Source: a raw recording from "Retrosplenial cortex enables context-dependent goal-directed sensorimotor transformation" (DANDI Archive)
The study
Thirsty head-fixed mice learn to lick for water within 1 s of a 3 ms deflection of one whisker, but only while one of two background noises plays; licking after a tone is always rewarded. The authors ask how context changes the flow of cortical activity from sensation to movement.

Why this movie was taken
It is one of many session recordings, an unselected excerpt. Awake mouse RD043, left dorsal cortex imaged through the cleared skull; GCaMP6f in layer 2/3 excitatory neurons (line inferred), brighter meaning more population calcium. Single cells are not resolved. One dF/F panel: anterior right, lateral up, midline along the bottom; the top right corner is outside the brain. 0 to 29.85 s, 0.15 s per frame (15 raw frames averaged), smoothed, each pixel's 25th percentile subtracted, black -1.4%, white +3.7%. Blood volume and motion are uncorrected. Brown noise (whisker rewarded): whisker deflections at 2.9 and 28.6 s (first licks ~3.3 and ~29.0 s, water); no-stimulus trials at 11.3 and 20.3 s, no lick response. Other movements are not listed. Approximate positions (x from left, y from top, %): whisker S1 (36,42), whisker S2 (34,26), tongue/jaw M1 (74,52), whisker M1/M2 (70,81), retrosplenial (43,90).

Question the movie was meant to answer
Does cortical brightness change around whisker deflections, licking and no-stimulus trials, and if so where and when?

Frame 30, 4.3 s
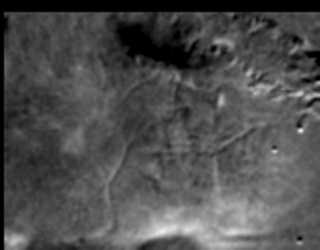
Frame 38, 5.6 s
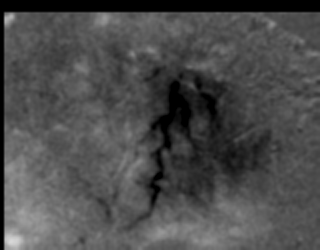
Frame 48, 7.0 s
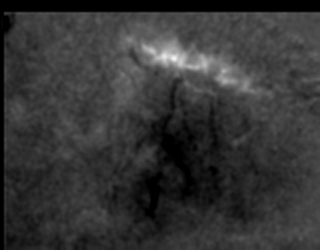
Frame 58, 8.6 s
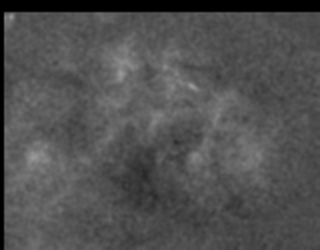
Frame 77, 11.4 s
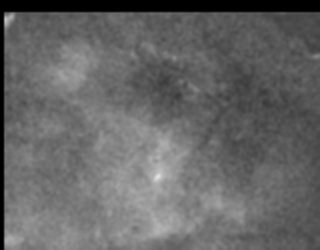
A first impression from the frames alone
Strong undriven central activity is not followed by the arterial dilation seen after licking. Seen: after the first licking bout the tree is strongly dark at 5.1-5.8 s. After the movement-like bout at 16.2-17.0 s, which strongly engages the same central cortex and shifts the brain, sampled frames at 17.4-19.5 s show only a faint dark centre and no tree. The bright sensory-frontal-visual bout at 24.6 s is also followed by no tree at 25.5-26.4 s. The summary made this contrast only with the weaker 11 s bout. Established: arterial dilation depends on local neurons and also on arousal, neuromodulators and recent vascular state. Inference: local layer 2/3 calcium alone does not predict dilation here. Lick bout duration, arousal, reward or an already dilated artery (fewer reserves late in the movie) could set the gain.

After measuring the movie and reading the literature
Cortical arteries darken after most licking-like bouts
In six short clips from four mice, branching surface vessels darkened about one to two seconds after 8 of 10 licking bouts but after only 2 of 18 other bright episodes, and the same pattern appeared in a mouse whose fluorescent marker cannot report nerve activity.

Needed but missing: lick, jaw, pupil and breathing traces, blood-corrected imaging and vessel diameter. Cause is therefore untested.

What is seen: after the mouse licks, a branching set of vessels running from the side of the cortex toward the midline darkens about a second later, then the tissue between branches darkens. Widening arteries absorbing fluorescence would look like this (inference). The first reader's contrast is correct. Central brightness peaked at 1.60% in the lick bout and at 1.40% and 1.58% at 16.7 and 24.6 s, with integrals of 1.10, 0.86 and 1.19 %.s, yet the tree changed by -0.67, +0.04 and -0.02. Exhausted reserve is unlikely, since a tree begins again at 29.4 s.

Across six 30 s clips from four mice, 8 of 10 lick bouts and 2 of 18 other bright episodes gave a tree change of at least -0.4 (hand-selected events, threshold set afterwards). Two licks in one clip were weak (-0.17).

The interpretation is narrower than proposed. The GFP mouse shows the tree after a lick and after a trial scored as no lick response in which the preparation moved. It also brightens 1.5-1.9% centrally beforehand, so uncorrected brightness cannot stand for layer 2/3 calcium. Being undriven is not the dividing line: an unlisted bout at 15 s in the same mouse's other movie gives a full tree. Edge displacement from that movie's first lick matches this bout (r up to 0.90) and both main licks, but only partly or negatively the main 15-17 s and 24.6 s episodes. It may have been unlisted licking. One unrewarded lick gave a tree.

Tree darkening followed medial brightening (rho -0.71) better than central peak (-0.53) or integral (-0.40), and left-out prediction rose from 0.52 (central) to 0.70 with the medial signal. Against this, the medial correlation is not significant within RD043 (p 0.22), where only motion is; central beats medial in two of six movies; a central-only kernel fits the small response after 16.7 s; and all models underpredict the lick tree.

Processing cannot create the transient tree, but masks drawn on dark episodes and clips cut around lick trials favour the contrast.

The best account is ordinary: a movement- or arousal-linked vascular response to licking-like behaviour. Nearest known is vessel occlusion of GFP in behaving mice, with movement-driven haemodynamics and early venous emptying also published. The passages read in the source paper analyse the first 120 ms and do not discuss it. What is new is only the lick/non-lick contrast in these clips. Brightness more than about a second after licking should be treated as partly vascular.

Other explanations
1) Local calcium decides after all. For: central peak correlates (rho -0.53); RD043's largest spontaneous bout (3.15%) gives a tree; lick bouts engage medial and motor cortex far more; early blood absorption lowers measured lick-bout calcium; a kernel on central brightness alone predicts the small response after 16.7 s about right (-0.75 against -0.63 z). Against: equal or larger integrals at 22.2 and 24.6 s give none, and the same kernel predicts only -1.17 for the -4.57 z lick tree. GFP also brightens 1.5-1.9% centrally and over 2% medially, so the channel is not clean calcium. As sole cause 0.2; as contributor 0.5.
2) Low vascular reserve late in the movie. Against: the tree starts again at 29.4 s. The late tree-minus-flank baseline is slightly brighter, not darker. 0.04.
3) Reward needed. Against: 1 unrewarded lick, the GFP no-response trial and RD043's 15.0 s bout give trees; licks on that unrecorded bout, and any water, are not known. 0.05.
4) Image shift. For: motion is the only significant predictor within RD043. Against: motion at 15-16.5 s is as large, gives paired bright/dark edges and no tree; the tree outlasts the motion (frames 40-48). 0.03.
5) General arousal, breathing or blood pressure: not separable here. 0.4 as co-factor.

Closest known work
Nearest, opened by keyword: PMC12119086. GFP signals in behaving mice, similar in size to activity sensors, inverse to vessel cross-section and behaviour-dependent. It even names chewing and licking as strong drivers of brain movement. It differs in two-photon focus and in locomotion/visual events. What is left here is only the lick against non-lick contrast at similar central brightness, in six uncorrected clips.
PMC8802326 (opened by keyword): fidgeting and facial/body motion drive much spontaneous haemodynamics; movement-driven dilation is said to correlate with neural activity and be blocked by local infusion, which counts against a non-neural drive.
PMC11931294 (opened by keyword): early blood decrease in large draining and meningeal veins before the arterial increase in locomotion; resembles the bright veins and midline before the tree here.
PMC6893036 (opened by keyword): locomotion blood-volume change is region-specific, absent or slightly reversed in frontal cortex; local block of activity nearly abolished the dilation in limb cortex. It cites Huo et al. 2014 (not opened).
Abstracts only: PMC7556878, PMC4922613 (locomotion dilates arteries; local plus global components); PMC9049970, PMC6493772 (task-related haemodynamics).

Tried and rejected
A 2nd-percentile vessel-darkness index also responded to motion and was replaced by tree minus flank. The automatic peak table lets some 3 s windows run into the next lick (main 1.65 s; GFP 18.6 s), so a hand-selected table was used; it omits second peaks within bouts and some events, such as other3 16.8 s (dip -0.62 in a check, after a strong 2.97% peak in the period after a rewarded lick). One combined script printed nothing and was rerun in parts. Motion-only kernels fail in rec_16214810 (r -0.19) and rec_16214664 (0.00).
Could processing have produced it? Subtracting each pixel's 25th percentile is constant in time and cannot create a transient tree; 0.15 s averaging is far shorter than the 3-4 s tree; clipping only shrinks it. The tree mask was drawn on the lick-bout darkening in the main movie (and on one dark episode in each other), which favours that event's depth and pattern and could miss dilation of other vessels. Excerpting matters: every clip starts about 3 s before a lick trial and is only 30 s long, so lick bouts are over-represented, non-lick movement is sparse, and the second main tree is cut off.

